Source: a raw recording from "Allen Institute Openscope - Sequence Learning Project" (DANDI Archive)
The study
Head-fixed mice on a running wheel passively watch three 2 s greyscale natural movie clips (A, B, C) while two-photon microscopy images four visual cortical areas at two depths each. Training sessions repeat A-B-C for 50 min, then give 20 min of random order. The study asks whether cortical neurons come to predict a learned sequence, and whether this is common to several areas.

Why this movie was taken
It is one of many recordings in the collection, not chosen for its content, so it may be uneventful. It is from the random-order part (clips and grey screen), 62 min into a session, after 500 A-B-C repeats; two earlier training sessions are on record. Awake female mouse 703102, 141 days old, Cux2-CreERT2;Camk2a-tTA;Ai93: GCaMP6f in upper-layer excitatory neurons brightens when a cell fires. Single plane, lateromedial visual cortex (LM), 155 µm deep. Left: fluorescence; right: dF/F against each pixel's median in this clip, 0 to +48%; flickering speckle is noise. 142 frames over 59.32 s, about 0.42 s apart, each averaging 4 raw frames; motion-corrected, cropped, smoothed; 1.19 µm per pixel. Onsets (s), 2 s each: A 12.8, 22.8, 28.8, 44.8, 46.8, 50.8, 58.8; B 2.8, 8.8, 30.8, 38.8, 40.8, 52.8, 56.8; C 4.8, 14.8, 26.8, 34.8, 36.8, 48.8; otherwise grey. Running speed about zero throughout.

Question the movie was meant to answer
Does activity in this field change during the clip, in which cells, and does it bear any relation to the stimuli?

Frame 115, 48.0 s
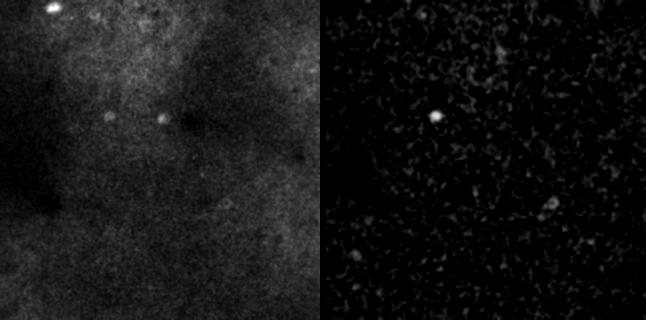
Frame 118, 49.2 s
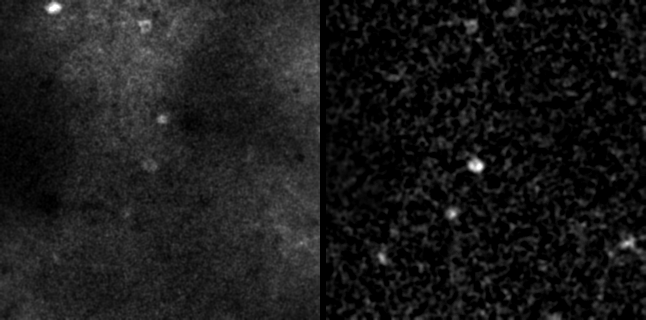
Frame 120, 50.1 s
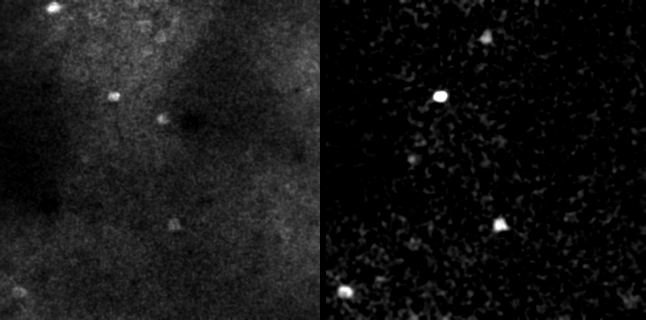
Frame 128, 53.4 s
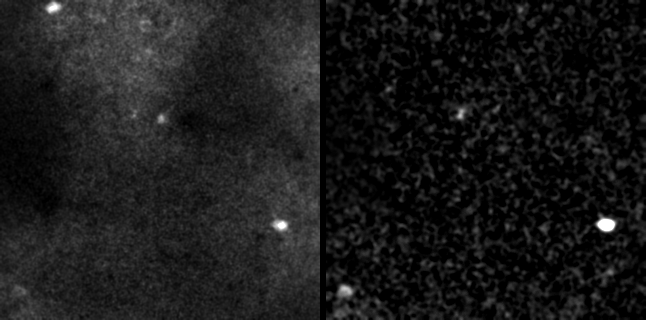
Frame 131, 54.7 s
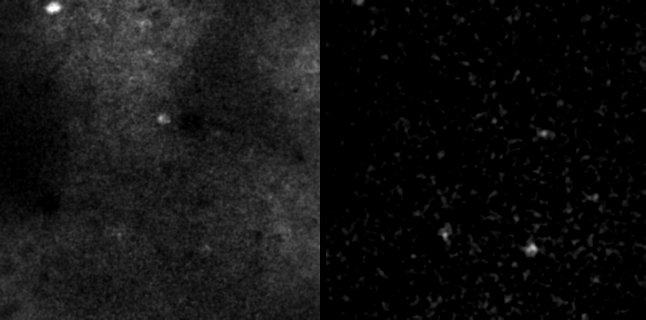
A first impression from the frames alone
C-active neurons fire under grey where the learned C would have followed B: a candidate omission response. The corner neuron saturates at 44.6 s, 1.8 s into grey that followed a B. It fires again at 56.0–56.8 s, 1.2–2.0 s into grey after another B, joined at 56.4 s by the upper C soma. After B the trained order predicts C, and both cells were active late in the real C at 50.1 s. The upper soma also fired alone under grey at 21.9 s, about 1.1 s into a C if the trained six-second cycle had kept running from the C at 14.8 s. The notes call these events spontaneous and did not align them to missing clips. Against prediction: the strong C neuron stays silent in these greys, no comparable event is seen in the greys after B at 10.8 and 32.8 s, and the corner neuron also fires in B at 53.4 s. Event times are seen in the frames; the omission reading is a post hoc inference from very few events, so chance is likely.

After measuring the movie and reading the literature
Two neurons fired during blank screen, probably by chance
Two neurons in a mouse visual area really did fire while the screen was blank, in one and two of the four blanks that followed clip B, but only one of them is tuned to the clip that training would have led the mouse to expect, and so few events cannot be told from chance.

The test that would settle this cannot be run here: aligning the cells to every grey of the 20 min block, before and after training. The excerpt holds four greys after B, and the same mouse's first-day excerpt holds none.

What is seen is real firing. Two somata brighten in grey with clear cell shape, in frames stable to 0.2 px, with peak z of 6.6-26. The two cells are not alike. The upper cell is a C neuron: 6 of 6 C clips, 0 of 13 A or B clips, though 4 of 6 with a stricter outline. In the same mouse seven days earlier it fired in 6 of 8 C clips and in none of ten greys; two days later, in 4 of 10 C clips. Its timing is stable and its reliability is not, much like movie responses in V1. The corner cell is not a C neuron. It is silent for 43 s, through five C clips, then fires in grey, A, C and B.

After B, the upper cell fires in 1 of 4 greys against 1 of 6 others (p = 0.67), the corner cell in 2 of 4 against 0 of 6 (p = 0.13). No threshold or outline gave less than 0.13. Against this, a whole-clip circular shift gave p = 0.015 for the corner cell; restricted to the period when that cell is active at all, a shift test comparing grey with clips gave 0.17. The most telling case is the grey at 32.8 s: it follows C, A, B in trained order, and 0 of 4 C cells fire. The grey at 54.8 s has the same context and 1 of 4 fires, starting near its normal latency but peaking about half a second late. The other three C cells are silent in all ten greys. A looser rule, six seconds after the last C, fits 2 of 5 greys (p = 0.22) and was chosen after the fact.

Firing in grey is common: 11 of 53 ROIs do it. I therefore infer spontaneous activity. I first thought a general rise in activity explained why the events come late, but without these two cells the rise stops after the first third, so their late timing is unexplained.

Averaging and processing could not make these events; picking a few from a 59 s excerpt could make the pattern. Elsewhere, only one grey after B could be scored, with 0 of 5 C cells active.

No source paper was found. The nearest work reports omission signals in V1 cells tuned to the preceding element; spiking data find none locked to the omitted image in visual cortex. Nothing new remains beyond one cell's anecdote.

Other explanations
1. Learned omission or expectation response (first reader). For: the upper cell is C-tuned; its 54.8 s grey has the full C-A-B context; onset at +1.15 s is close to its C latency; the 21.9 s event fits a running 6 s cycle. Against: silent in 3 of 4 greys after B including C-A-B-grey at 32.8 s; the other three C cells silent in 10 of 10 greys; peak about 0.5 s later than its six C responses; the 6 s rule gives 2/5 v 0/5, p = 0.22 (1/5 v 0/5, p = 0.50, stricter ROI), chosen after seeing the data. About 4%.

2. Spontaneous reactivation of a C ensemble. For: a C-tuned soma fires in grey. Against: 1 of 4 C cells each time; the 0-1 other active ROIs are not C cells. About 4%.

3. B-offset or grey-onset response of the corner cell. For: 2 of 4 greys after B, p = 0.015 by whole-clip shift. Against: silent in the other 2, also fires in B and C, timing +0.3 to +1.8 s. About 6%.

4. Artefact of motion, neuropil or processing. Against: shift at most 0.2 px, soma-shaped difference images. Under 1%. Averaging four raw frames limits timing to 0.42 s and could blur the latency difference; it cannot create a grey event 0.5 s or more after the previous clip in a cell silent during that clip. Display clipping limits only amplitudes in the right panel. Excerpting 59 s and selecting events afterwards can produce the apparent pattern.

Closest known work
Nearest: PMC10849505 (Price and colleagues; passages opened). Two-photon L2/3 mouse V1, multi-day ABCD grating training; activity rises when an expected element is omitted by holding the previous one. Same: passive sequence learning, L2/3 excitatory cells, omission question. Differs: V1, 250 ms gratings, held image rather than grey, 244 B-responsive cells in the ratio test with pre-training baseline. The effect is in cells selective for the preceding B, not for the missing C. Nothing is left here as new beyond an anecdote in one LM cell.

PMC12094227 (passages opened): image omissions in a change-detection task; visual cortical neurons ramp but show no time-locked response at the expected time. Same: omitted natural images, mouse visual areas. Differs: spikes, active task, brain-wide.

PMC8397750 (passages opened): V1 movie responses are sparse episodes stable in time, variable in gain over weeks. Same: the upper cell's stable latency and variable reliability. Differs: V1; about movie responses, not omissions.

PMC8376248 (abstract only): L2/3 ensembles in spontaneous and evoked activity. No sequence training.

PMC11787536 (abstract only): VIP and excitatory omission signals in Allen Visual Behavior data; task differs.

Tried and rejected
First automatic ROI detection gave 1,453 duplicate ROIs on saturated blobs; its population count was discarded for watershed ROIs (53).
A rise in general activity as the reason for the late events was weakened on recheck: the rise between the middle and last thirds came from the two cells themselves.
Threshold and ROI sensitivity: z from 3.5 to 6, with and without dF/F>0.1, two ROI types. No comparison of greys fell below p = 0.13.
Equivalent omission test for other clips: A cells after C 0 of 2 greys, B cells after A 0 of 1.
Cells tracked across days: upper, strong C and third C match (local correlation 0.81-0.94). Corner identity is uncertain in rec_16015770 (0.58), so not used.
Positive control: the strong C cell is found in 6 of 6 C, 0 of 13 A/B, 0 of 10 greys at every threshold.

